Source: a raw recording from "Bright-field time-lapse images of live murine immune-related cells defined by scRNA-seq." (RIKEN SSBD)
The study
The depositors filmed single live mouse cells, isolated each with an automated cell picker and assigned its type by single-cell RNA sequencing. One set covers three cell lines (T cell, leukemia, hematopoietic progenitor), the other primary blood CD4+ T, CD8+ T and B cells.

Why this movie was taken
It is one of many recordings pairing a cell's bright-field appearance over time with its sequenced type; it was not chosen for a particular event. This cell was typed as the leukemia line; the three lines were apparently imaged as a mixture (inferred from the file name). Unlabelled transmitted light, one focal plane, Nikon Ti2-E, 20x objective; grey levels are optical contrast and depend on focus, not a reporter. 30 frames, 1 min apart, 0 to 29 min. The 32 x 32 µm crop was enlarged 4x (0.08 µm per pixel as shown), with fixed contrast and no averaging. It appears re-centred on the cell each frame, so travel cannot be measured. Any other cell in view is of unknown type. No treatment is recorded; medium, temperature and substrate are unknown.

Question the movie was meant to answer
What do the outline, surface and internal texture of this cell look like over 29 min, and do they change?

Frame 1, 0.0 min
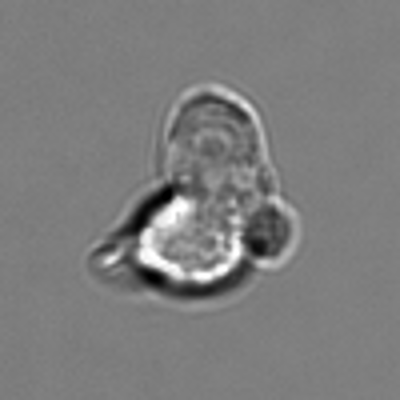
The system is a single mouse leukemia cell, a blood-lineage cell that grows without normal restraint. Beneath its plasma membrane lies a thin actin–myosin cortex. In other leukocytes, cortical tension rounds the cell, actin polymerisation pushes out protrusions, and local detachment of membrane from cortex lets cytoplasmic pressure inflate blebs. The recording asks how outline, surface and internal texture behave over 29 min without any recorded stimulus, so shape changes must be read from unlabelled optical contrast alone.

At the start the cell is far from a resting sphere. A thick, strongly refracting body about 9 µm across holds granular cytoplasm, and a broad, smooth-edged lobe extends from it, bringing the total length to roughly 18 µm. The lobe's fainter rim suggests it is thinner or lies at a different height. A round, smooth protrusion about 4 µm wide sits on the flank, resembling a bleb, while a narrow process tapers away on the opposite side, perhaps a retraction tail or uropod-like extension. This asymmetry fits a polarised, contractile cell, but one frame cannot show which parts are advancing. Blebbing from stress or early death, or a second cell pressed against this one, also remains possible. No nuclear boundary can be identified confidently.

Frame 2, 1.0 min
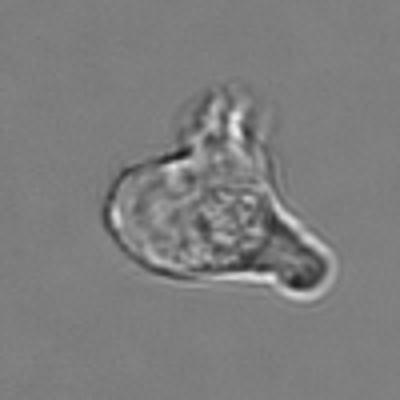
The leukemia cell remodels its whole outline within a minute, which points to a highly dynamic cortex rather than a fixed polarity. The broad smooth lobe is gone, and streaked, fold-like projections about 5 µm long now occupy that side. These are probably actin-driven ruffles or the creased membrane of a retracting lobe. The opposite flank has filled out into a smooth, rounded front, while the narrow process is no longer distinct. The body's strong refractive rim has faded, so the cell may have flattened or turned relative to the focal plane; rolling could account for part of the change.

A blunt finger, with a tip roughly 4 µm across, now joins the body through a broad neck. If this is the earlier round protrusion, that continuity weakens the second-cell explanation. Coarse granules gather at its base but largely spare the finger, except for one compact dark spot about 1 µm wide near its tip. The round protrusion held a similar spot at 0 min, which supports their being the same structure, although the spot touches the rim and edge contrast may add to it. Such rapid reshaping suggests a living, contractile cell, though stress blebbing remains possible.

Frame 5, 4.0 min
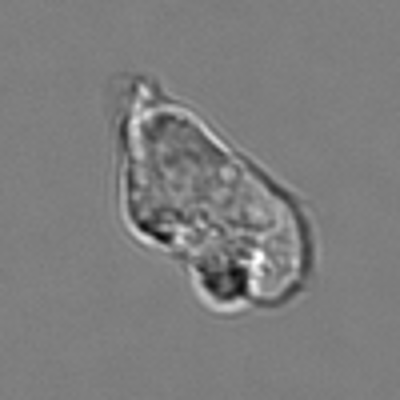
The leukemia cell keeps cycling through extension and retraction while holding on to one stable feature, the blunt knob, which suggests a persistent contractile pole. The knob stays about 4 µm wide and attached throughout. A smooth, finely textured lobe swells beside it by 2 min, and by 3 min that region is a thin, folded veil. At 3 min the cell also stretches to roughly 25 µm, with a thick extension at the far end. By 4 min it has shortened to about 21 µm, leaving a narrow tip there, while a smooth lobe again borders the knob.

Blebs in other cells usually retract within a minute or two, so this persistence weakens my earlier bleb reading and favours a uropod-like structure, where myosin contraction probably concentrates. Coarse granules crowd at its base. The knob's opposite edge contrast to the lobe suggests they lie at different heights. Repeated, localised remodelling argues against generalised death blebbing, but travel direction remains unknown.

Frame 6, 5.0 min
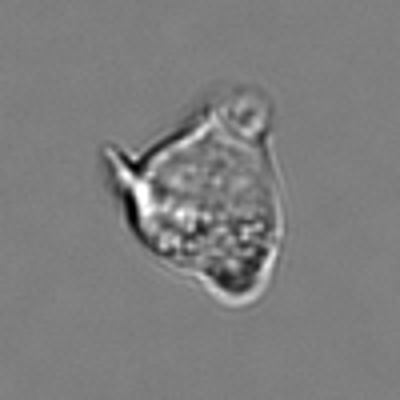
The leukemia cell contracts along its long axis and redistributes its protrusions, consistent with strong cortical tension over part of the surface while membrane pushes out elsewhere. It shortens from about 21 to 18 µm, and the smooth lobe beside the knob is gone. The knob itself has broadened into a tapering pole continuous with the body, so it is a region of this cell rather than a neighbour, though its shape is less fixed than I suggested.

Coarse granules now form a wide band on the knob side, while the opposite half stays finer-textured. In migrating leukocytes organelles often gather behind the nucleus, so this probably supports a rear-like pole, but the nucleus is not resolved. At the far end a rounded, faint protrusion about 4 µm wide appears beyond a curved line; it could be a bleb leaving its old cortex behind, or a curled ruffle. A sharp, roughly 4 µm spike on the flank may be the earlier narrow tip, shifted as the cell turned, or a new retraction fibre.

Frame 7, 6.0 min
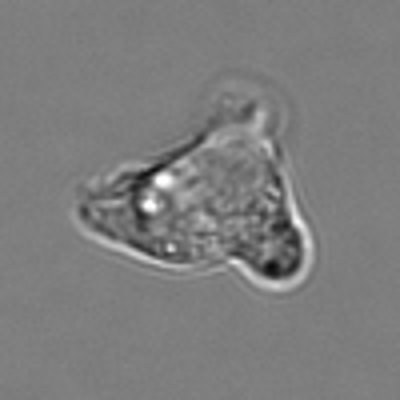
The leukemia cell spreads a new broad protrusion from its flank while keeping the blunt pole, so it now has three extensions instead of one clear axis. Where the sharp spike stood, a tapering, fold-streaked lobe reaches about 5 µm beyond the granular body. This is probably actin-driven spreading, though unfolding or rotation of the spike could contribute. My retraction-fibre reading of that spike therefore looks less likely.

The blunt pole becomes a rounded knob again, about 5–6 µm across, with a notch on one side where the cortex may be constricting. A compact dark spot about 1.2 µm wide lies near its tip, much like the one seen there at 1–2 min, so the pole may be carrying the same organelle as it reshapes. The coarse granule band has dispersed, and two compact, highly refractile bodies about 1.5 µm wide sit at the new lobe's base. These could be vacuoles, lipid droplets or clustered granules; focus could exaggerate their appearance. The far-end protrusion persists as a blurred, haloed form, probably out of the focal plane.

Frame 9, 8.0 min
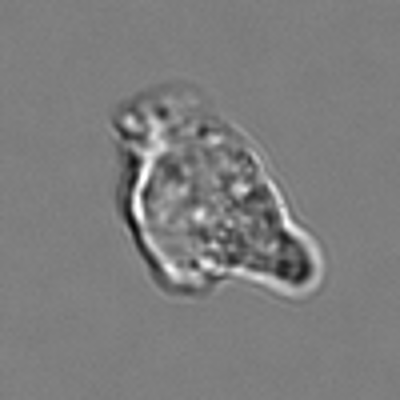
The leukemia cell returns to a single axis, with one blunt pole and active membrane opposite it, suggesting that competing protrusions have been resolved. By 7 min the tapering flank lobe and the far-end protrusion no longer stand apart. Instead, a corrugated zone about 3–4 µm deep, with several roughly parallel folds, faces away from the knob, probably dorsal ruffles or surplus membrane creasing as the lobe retracts.

By 8 min most of that side is a smooth, strongly refracting edge, fitting membrane drawn back over a thicker body, though a shift in height could add contrast. Fold-like protrusions remain at one end of the edge, in a faint lobe with a small rounded tip. The knob narrows into a tapering pole but keeps its dark inclusion, so it probably carries organelles as it reshapes. Coarse granules again concentrate toward it, so their dispersal at 6 min was brief. This strengthens the front–rear interpretation, without establishing travel direction. The paired refractile bodies cannot be followed reliably.

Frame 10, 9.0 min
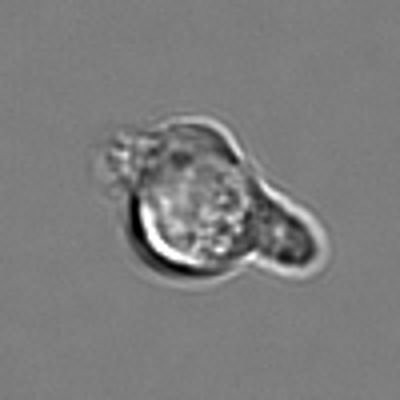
The leukemia cell rounds up its main body while keeping the blunt pole extended, which fits a contraction that pulls in the spread membrane and makes the cell thicker. Within a minute the angular body becomes a compact, near-round mass about 10–12 µm across, bordered on one side by a much stronger refractive crescent. Focus could exaggerate that edge, but the outline itself has also rounded.

The broad faint lobe opposite the knob has shrunk to a small tuft of folds about 3 µm across, probably surplus membrane or remaining ruffles. The knob has become a blunt, nearly parallel-sided extension about 6 µm long, set off by indentations at its base. Cortical tension around this neck may be pushing cytoplasm into it, although rounding of the body alone would also expose more of its length. Its dark inclusion persists, and coarse granules cluster just inside the neck. The neck stays broad and the parts unequal, so there is no evidence of division.

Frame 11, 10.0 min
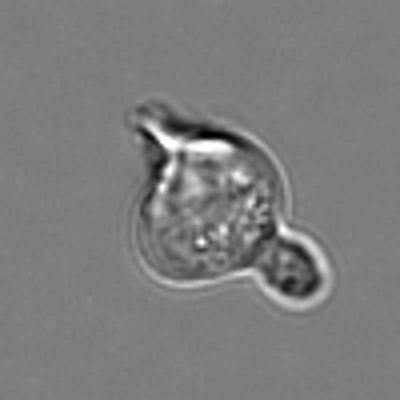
The leukemia cell narrows the neck of its persistent pole while its body broadens, suggesting that tension stays focused at the neck as cytoplasm or membrane relaxes outward elsewhere. The neck shrinks from about 6–7 to 4–5 µm, and the parallel-sided extension becomes a shorter, rounder knob that still holds its dark inclusion. An actomyosin ring could tighten this neck, but the bulging shoulders beside it or a slight turn could produce the same outline.

The body's short dimension grows from roughly 10 to 12 µm. Its strong refractive crescent gives way to a thin rim bordering finely textured cytoplasm, so that flank has probably flattened or spread, and the rounding at 9 min was brief. Opposite the knob, the tuft of folds becomes a tapering projection about 4–5 µm long, with bright ridges converging at its base. This looks like membrane gathered under tension, perhaps at an attachment, though active protrusion is possible. Granules remain in an arc toward the knob, supporting stable internal polarity.

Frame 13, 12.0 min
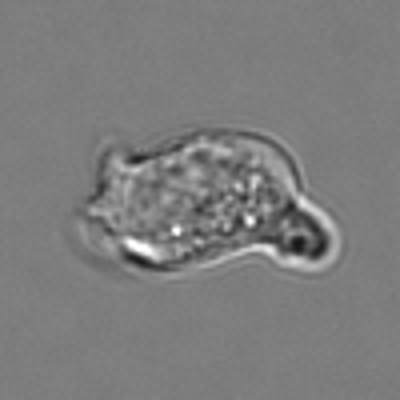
The leukemia cell replaces its narrow projection with a broad active margin and then lengthens along the knob axis, consistent with protrusion at one end and a contractile pole at the other. By 11 min the projection and its converging ridges have given way to small, irregular lobes, so any attachment there was brief. These are probably ruffles, although small blebs would look similar. By 12 min the body has stretched from about 12 to 15–16 µm and slimmed slightly, ending in a broad edge with short points and a faint, out-of-focus veil.

The knob keeps its dark, round inclusion, about 1.5 µm wide. A fine line crosses its neck at 11 min but is gone by 12 min, when the neck is slightly wider, suggesting a transient fold or cortical band rather than a separating membrane. The constriction has therefore partly relaxed. Beside the neck, a smooth, granule-poor crescent has appeared where similar lobes formed earlier, perhaps as membrane lifted from the cortex. Granules remain concentrated toward the knob.

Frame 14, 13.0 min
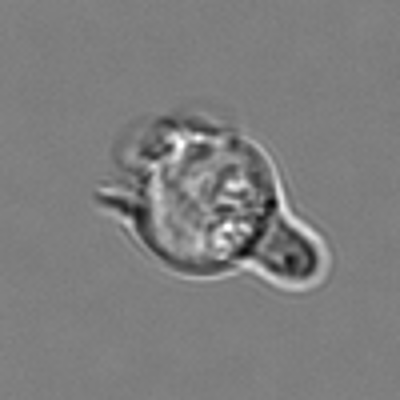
The leukemia cell contracts again, pulling its stretched body back into a near-sphere while sparing the knob, so extension and rounding alternate around a stable pole. The body shortens within a minute from about 16 to 11 µm, and the broad front gives way to a narrow spike about 4 µm long beside blurred, folded lobes. The spike is probably a retraction fibre or a gathered membrane fold left as the margin withdrew. The folds fit excess membrane being released as the cell rounds, although ruffling would look similar.

A dark arc now separates body from knob, completing the body's round contour. The earlier line across the neck therefore has a stronger successor, perhaps a cortical actomyosin band, but a deep crease or a height difference could give this contrast. Coarse refractile material is packed against the body side while the dark inclusion stays in the knob, so the arc may restrict organelle passage. The neck remains about 5 µm wide, so nothing is pinching off. The smooth crescent is gone, confirming it was transient.

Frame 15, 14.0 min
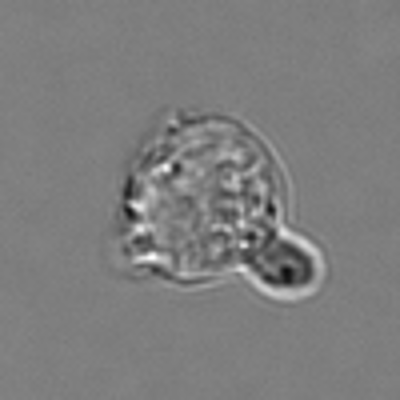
The leukemia cell relaxes from its rounded state and spreads its body while keeping the knob compact, so the last contraction lasted only about a minute. The body widens from roughly 11 to 13-14 µm and loses its thick refractive edge. The knob keeps its strong rim, so flattening explains this better than a focus shift of the whole cell, though a tilt could contribute. Cortical tension has probably fallen over the body but not at the pole.

The dark arc at the neck has broken into a few patches, and granular material now reaches the neck. This weakens my suggestion that the arc restricts organelle passage; a transient crease or cortical band fits better. The neck is still about 4.5-5 µm wide, and the dark inclusion stays in the knob.

Opposite the knob, the spike and folded lobes have been replaced by a short, ragged margin, probably small ruffles or remaining folds. A thin, smooth rim borders the flank beside the neck, perhaps newly spread membrane or a shallow bleb.

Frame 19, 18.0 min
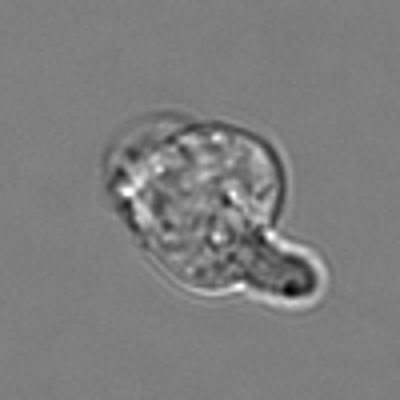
The leukemia cell forms and resolves two competing fronts, ending with one rounded body, its old pole and a new thin veil. By 15 min the body has flattened into a finely textured sheet about 21 µm long, spreading to either side of the knob, probably by actin-driven protrusion at both ends. By 16 min one arm has rounded into a thick, strongly refracting lobe about 7 µm wide, while the other carries a granular, folded or blebbing extension.

From 15–16 min, very faint straight lines also run a few micrometres out from the knob's tip. They are probably thin retraction fibres or membrane tethers, a first hint that this pole is attached behind.

By 17 min both arms are gone and the pole is larger, about 9 µm long. The rounded lobe was probably drawn into it as a withdrawn front joining the rear, though rotation could mimic this. A dark line crosses the neck again as the cell draws in, then fades by 18 min, which ties it to contraction. The pole has since slimmed to about 4–4.5 µm, still holding its inclusion, now near the edge. Rounding near 9, 13 and 17–18 min hints at a rhythm, but three episodes cannot establish one.

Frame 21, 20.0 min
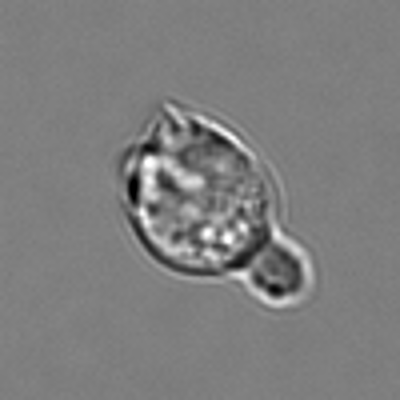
The leukemia cell contracts again and withdraws its thin veil, so the pause at 18 min was only partial relaxation. By 19 min the broad body has become a sphere about 12 µm across, and the veil has collapsed into faint folds beside a straight spike about 5 µm long. The spike has two edges, fitting a gathered membrane fold or retraction fibre rather than fresh filopodial growth. By 20 min it is only about 2 µm long, probably drawn in or overtaken as the body lengthens into an oval.

The knob shortens to a rounded cap about 4–4.5 µm wide, keeping its inclusion. The dark neck band returns with rounding and is thicker at 20 min, supporting its link to contraction, though a deep crease would look the same. Several bright, vacuole- or droplet-like bodies about 1 µm wide now sit behind it, and granules stay knob-ward. Rounding again so soon after 17 min argues against the regular rhythm I suggested.

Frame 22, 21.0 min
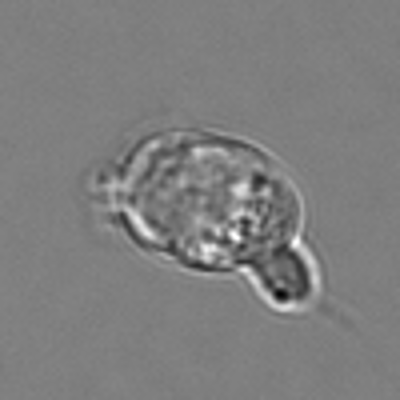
The leukemia cell relaxes its neck and smooths its body into an oval about 15 by 11 µm, while the thread behind its persistent pole becomes much more distinct. The thick dark band at the neck reduces to remnants at its sides, leaving cytoplasm visibly continuous into the knob, which lengthens slightly. This again ties the band to contraction rather than to a lasting barrier, though a small tilt could also hide a crease.

A thread, clear for about 3–4 µm and fainter beyond, now runs from the knob's tip in line with its axis, where only very faint lines were traceable from 15–16 min. It may have thickened, or come nearer to focus. It is probably a retraction fibre or membrane tether still stuck to the substrate, which would support a trailing rear; a filopodium remains possible, and travel is not measurable here. At the opposite end, the spike is gone and a small, blurred tuft of folds protrudes about 3 µm, perhaps a new ruffle. Granules stay knob-ward and the dark inclusion remains near the tip, so internal polarity persists.

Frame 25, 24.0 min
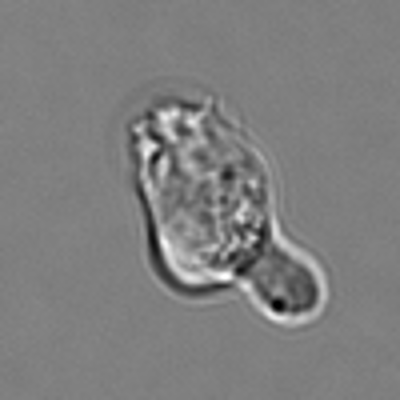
The leukemia cell completes another round of protrusion, rounding and re-extension, with its trailing thread drawn out along the way, which strengthens the rear reading of the knob. At 22 min the knob lengthens to nearly 6 µm and the thread is at its most distinct, running more than 5 µm and beyond the view. At 23 min it is a much fainter straight line, still reaching the edge of the view, and by 24 min it is at the limit of detection. Fading without visible shortening fits a membrane tether or retraction fibre that thins or leaves focus, so a break is not shown. A filopodium now seems less likely.

At the opposite end, the small tuft becomes a thick folded projection at 22 min, then collapses to a compact refractile remnant as the body rounds to about 11–12 µm. By 24 min the body is about 15 by 10 µm, with a new crumpled front, probably ruffles, oblique to the knob. The front is thus rebuilt within a minute while the rear persists. Granules crowd inside the neck, where dark edge contrast remains despite elongation, so that band does not track rounding strictly.

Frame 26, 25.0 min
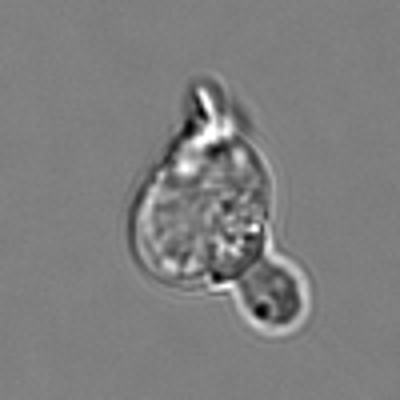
The leukemia cell withdraws its crumpled front and gathers it into a single spike, while the flank beside the neck relaxes outward, so contraction is uneven over its surface. The body shortens from about 15 to 12 µm as the broad front narrows to a spike about 3–4 µm long, with bright folds converging at its base. Collapse of the whole front into this point favours gathered membrane or a retraction fibre, although one-minute sampling could hide new protrusion. On the flank, the thick refractive edge gives way to a smooth, thin-rimmed bulge, probably membrane spreading or cytoplasm displaced from the shrinking front; a slight turn could contribute.

The knob keeps its length and its inclusion. A faint straight thread is again traceable beyond its tip, close to the earlier direction, so the fading at 24 min was probably lost contrast rather than a broken tether. The neck's edge contrast becomes a continuous arc, convex toward the knob, enclosing packed granules. That curvature makes the rounded end of the body, lying at a different height from the knob, at least as plausible as an actomyosin band.

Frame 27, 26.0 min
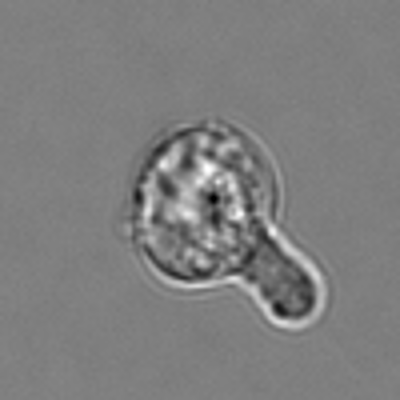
The leukemia cell completes its retraction and rounds up while its persistent pole slims and lengthens slightly, so contraction of the body again spares the rear. The spike and its converging folds disappear within a minute, leaving a nearly smooth body about 12–13 µm across. The knob gains only about 0.5–1 µm, reaching roughly 5.5–6 µm, but its sides become nearly parallel as the shoulders at the neck smooth out. Cytoplasm squeezed through the neck could lengthen it, as could drag along the thread still faintly traceable behind it; a slight turn could contribute as much.

The neck arc breaks into patches just as the body rounds, which further weakens my link between that band and contraction and favours changing overlap or a crease. Beside the neck, a smooth, granule-poor crescent about 2 µm deep lies outside a beaded inner line, suggesting a shallow bleb lifted off its cortex, though a thin spread margin is possible.

Coarse texture now fills the body, including a dark central spot. Either granules have dispersed from the knob side, or front folds now lie above or below the body, where focus exaggerates them.

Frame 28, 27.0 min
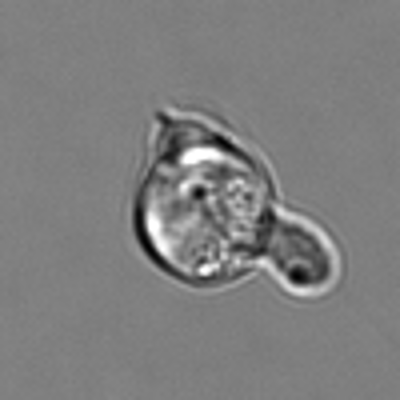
The leukemia cell rebuilds a front within a minute of rounding, again roughly opposite its persistent pole. A smooth-sided cap, about 3 µm deep and drawn into a small pointed corner, now extends beyond a strongly refracting curve that continues the body's rounded outline. Actin-driven spreading anchored at the corner is plausible, but membrane lifted off the cortex as a broad bleb could look similar. The shallow crescent beside the neck is gone; it may have subsided or shifted round the flank, which one-minute sampling cannot distinguish.

The knob shortens slightly, to about 5 µm, and swings by roughly 10–20° relative to the body, so either the rear pivots or the cell turns slightly. Its inclusion stands out more strongly, perhaps through focus. Coarse granules again occupy the knob side while much of the far side looks finer, so the spread texture at 26 min was temporary and probably included overlying folds. The dark central spot remains, favouring a discrete body over a passing crease.

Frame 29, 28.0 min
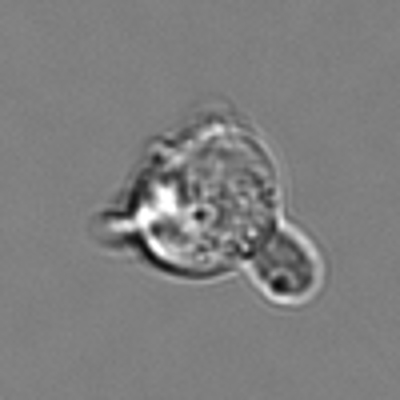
The leukemia cell dismantles its new cap within a minute and pushes or gathers membrane at another site, so its front remains unstable while its rear persists. The smooth cap and pointed corner give way to a crumpled margin of small lobes, probably folded or ruffling membrane, with a faint out-of-focus fringe beside it. Any anchorage at that corner was therefore brief.

A blunt, blurred process about 3–4 µm long now leaves the flank, with strongly refracting material at its base. Gathered membrane under tension is plausible, but it could be a new protrusion above or below focus. The knob swings another 15–20° in the opposite sense to the shift of the front, so simple in-plane turning of the whole cell cannot explain both.

The neck stays about 4–4.5 µm wide, and the knob keeps its inclusion. The dark central spot persists, supporting a discrete body, while coarse texture again extends across much of the knob-side half.

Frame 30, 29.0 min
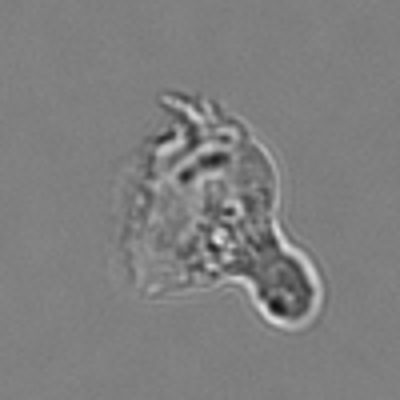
The leukemia cell ends the recording by relaxing and spreading its body, again without losing its rear. Within a minute the thick refractive edge and blunt flank process give way to a thin, faint-rimmed sheet that fans out opposite the knob to a shallow corner, probably through actin-driven spreading as cortical tension falls. The knob keeps its strong rim, so a whole-cell focus shift is unlikely, though a tilt could contribute.

On an adjoining side, the crumpled margin becomes several coarse, roughly parallel folds, one projecting about 4 µm. These are probably ruffles, though surplus membrane could crease similarly.

The neck stays about 4–4.5 µm wide but flares smoothly into the body without a clear dark band, fitting a height step that softens as the body flattens. Refractile granules gather toward the knob, leaving the new sheet finer-textured. A dark spot with a bright halo may be the earlier central body, shifted inside the cell. Over 29 min, fronts were repeatedly rebuilt around one lasting pole, with no division or generalised death blebbing.

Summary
This mouse leukemia cell behaves as a polarised, contractile cell: one long-lived, probably uropod-like pole persists while membrane opposite it is repeatedly built and withdrawn. Actin-driven spreading probably extends the front and actomyosin tension probably rounds the body, but neither is labelled.

At 0 min a thick body carries a smooth lobe and a round flank protrusion, probably the later knob. By 1 min the lobe has become folds, and the body stretches to about 25 µm at 3 min. Competing extensions at 5–6 min resolve into one axis by 8 min. The body then alternates, at irregular intervals, between compact, rounded forms about 11–13 µm across (clearest at 9, 13, 19–20, 23 and 26 min) and spread or elongated ones (12, 15–16, 21–22, 24 and 29 min). Its outline covers about a quarter more area when most spread (3 and 15–16 min) than when most compact. Fronts appear as lobes, veils, ruffle-like folds or spikes, often lasting only a minute or two. The knob lengthens and shortens but never disappears, and coarse granules usually gather toward it. The cell shows no division or generalised death blebbing.

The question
The movie answers this clearly for outline and partly for surface and internal texture. The outline changes almost every minute, yet keeps a blunt, smooth-rimmed knob (8, 14, 24 and 29 min). The surface is smooth over the knob and flanks but folded or ruffled at the changing front (1, 7, 24 and 29 min). The cytoplasm is granular, usually coarser toward the knob and finer opposite (most clearly at 11, 15–16 and 21 min), though this gradient is lost or blurred at 6–7, 17, 26 and 28 min. One focal plane cannot separate flattening, tilt, folds and true organelle movement, and the nucleus is unresolved. Of three other recordings of this line, one keeps a similar knob throughout, one starts rounded and builds a knob by about 22 min, and one stays round with brief spikes. A single T-cell-line and a single progenitor recording showed no lasting knob in the frames compared. The knob therefore recurs in this line but is not constant, and these few cells cannot show that it is specific.

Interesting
1. The knob outlasts many fronts and, from 8 min, points in roughly the same direction in the field. A self-maintained rear could hold polarity without a stable leading edge; in T cells, a stable uropod needs microtubules (PMC2808253), and ezrin-family proteins and myosin II help form it (PMC3619129). I am confident of the persistence, less so of the rear identity. Uncropped tracking, with labelled myosin II and ezrin, and ROCK or microtubule inhibition would test this.

2. A dark inclusion about 1.2 µm wide stays in the knob, clearly from 6 min, while the neck remains open. A similar spot is already there at 0–2 min, but crowding at 4 min prevents continuous tracking. It could be a lysosome, lipid droplet or vacuole held by the cytoskeleton; in migrating dendritic cells, lysosomes move to the uropod and promote its contraction (PMC8184920). Retention looks likely, but its identity is unknown. Organelle dyes, z-stacks and actin or microtubule disruption could identify it and its anchor.

3. A straight thread trails from the knob's tip. It is very faint from 15–16 min, distinct at 21–22 min, almost lost at 24 min and faintly traceable again at 25–29 min, so no break is shown. Another cell of this line trails a similar thread from its knob. A lasting adhesion or tether could hold and stretch the rear. Contraction pushing cytoplasm into the knob is less well supported, because the knob lengthens in some roundings (13 and slightly at 26 min) but shortens in others (19 and 23 min). I am fairly confident of the thread, not of its attachment. Faster volumetric imaging, interference reflection and non-adhesive substrates would separate these.

